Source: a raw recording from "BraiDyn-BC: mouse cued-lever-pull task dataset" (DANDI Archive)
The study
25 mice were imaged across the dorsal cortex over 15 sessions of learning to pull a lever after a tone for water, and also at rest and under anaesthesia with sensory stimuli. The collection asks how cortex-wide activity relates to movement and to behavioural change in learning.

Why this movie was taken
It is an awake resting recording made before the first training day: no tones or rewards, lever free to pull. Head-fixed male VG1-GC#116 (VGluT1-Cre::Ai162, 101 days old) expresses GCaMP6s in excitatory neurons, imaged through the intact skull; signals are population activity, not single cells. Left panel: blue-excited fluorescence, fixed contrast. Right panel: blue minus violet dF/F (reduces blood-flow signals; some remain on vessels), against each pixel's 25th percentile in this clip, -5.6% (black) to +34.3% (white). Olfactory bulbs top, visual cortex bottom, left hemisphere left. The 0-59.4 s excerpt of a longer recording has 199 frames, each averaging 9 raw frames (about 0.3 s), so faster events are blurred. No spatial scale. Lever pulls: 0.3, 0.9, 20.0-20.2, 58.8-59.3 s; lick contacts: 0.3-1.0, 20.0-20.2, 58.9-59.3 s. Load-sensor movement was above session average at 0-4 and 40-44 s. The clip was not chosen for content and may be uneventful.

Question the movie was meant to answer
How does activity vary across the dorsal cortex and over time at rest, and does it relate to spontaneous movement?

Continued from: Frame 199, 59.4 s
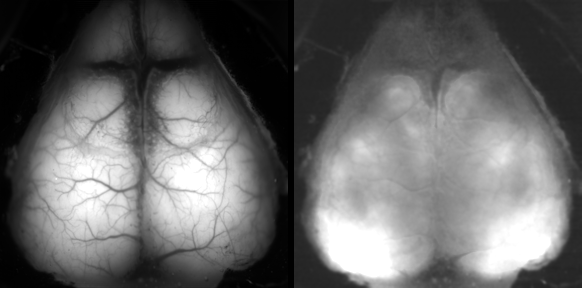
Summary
Excitatory neurons of the dorsal cortex moved through recurring regional patterns, usually paired across the hemispheres. GCaMP6s reports their pooled calcium, so shared thalamic, callosal or arousal input could produce the pairing. Movement at 0-4 s accompanied a shift from frontal-anterolateral cortex to medial, probably limb/trunk, and visual cortex, with active olfactory bulbs. Lateral, probably barrel, cortex then took over (6.6-7.8 s); it lies where whisker stimulation activates this mouse's cortex under anaesthesia. From 14 to 19 s activity passed from visual to frontal to retrosplenial and back to visual cortex, while barrel cortex fell to a deep trough (16.8 s). Around the 20 s pull, frontal cortex preceded medial foci. Barrel states returned near 26, 37.5, 46 and 51-57 s. Brief visual bursts came at 29.7, 31.2, 32.4 and 34.5 s, alternating with frontal states from 32 s. Movement at 40-44 s brought a frontal pulse, then limb/trunk and visual cortex and the bulbs. From 58.5 s medial foci preceded the last pull; visual, frontal and lateral sensorimotor cortex followed, ending strongly active at 59.4 s. The sharp visual bursts are nearly as large before blood correction, so they are probably neural; blood signal inflated the medial peak at 42.6 s and the broad rise at 57 s.

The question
Partly answered. The movie shows clearly that resting activity is regional, largely bilateral and changes within about a second: compare frontal activity with barrel suppression (16.8 s), barrel activity (7.8 s, 26.1 s) and visual dominance (31.2 s, 59.4 s). Its relation to movement is selective. Across two-second averages, load-sensor movement correlated with medial somatosensory cortex and the bulbs (r about 0.7), weakly with visual cortex (0.35) and not with anterolateral frontal or barrel cortex. Two other resting mice also raised medial, visual and bulb signals most during movement. Here the link rests on two movement periods and disappears in medial cortex outside them and the pulls. All three pull episodes, and the 40.8 s movement onset, had frontal or sensorimotor activity, but order varied: frontal first at 20 s, medial first at 58.5 s. In this mouse's session after training, pulls followed on average a visual-midline rise, then frontal and then medial activity, much as around 20 s. However, strong activity also arose without pulls, licks or high load (7.8, 26.1, 31.2 s). Few movements, unmeasured whisking and arousal, and residual artifact prevent causal or preparatory claims.

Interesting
1. Barrel cortex repeatedly alternated between bilateral troughs (16.8, 32.1 s) and peaks (7.8, 26.1, 57.0 s). Whisking bouts or changing inhibition could explain this. I am confident of the swings, which are present before blood correction, but unsure of the cause; troughs are relative to a percentile baseline and reach the display floor. Whisker video, a GFP-control mouse and thalamic or interneuron recording would test it.

2. The olfactory bulbs and visual cortex rose together (14.1 s) but also separately: visual without bulbs (15.9, 31.2 s), bulbs without visual (27.3 s). Sniffing and arousal may therefore be separate drives. The dissociation is moderately secure, though blood signal deepens the bulb lows. Breathing and pupil recordings, with lagged correlations, would test it.

3. Visual cortex sometimes rose on one side first or more strongly: left at 13.5 and 58.8 s, right at 18.0-18.9 and 46.8 s. The other side caught up within about 0.6 to 1.2 s, except at 46.8 s. This could reflect uneven visual input or callosal spread. The asymmetries are also present before blood correction, so I am moderately confident of them but not of the cause. Unaveraged frames, eye tracking, darkness and callosal silencing would help.

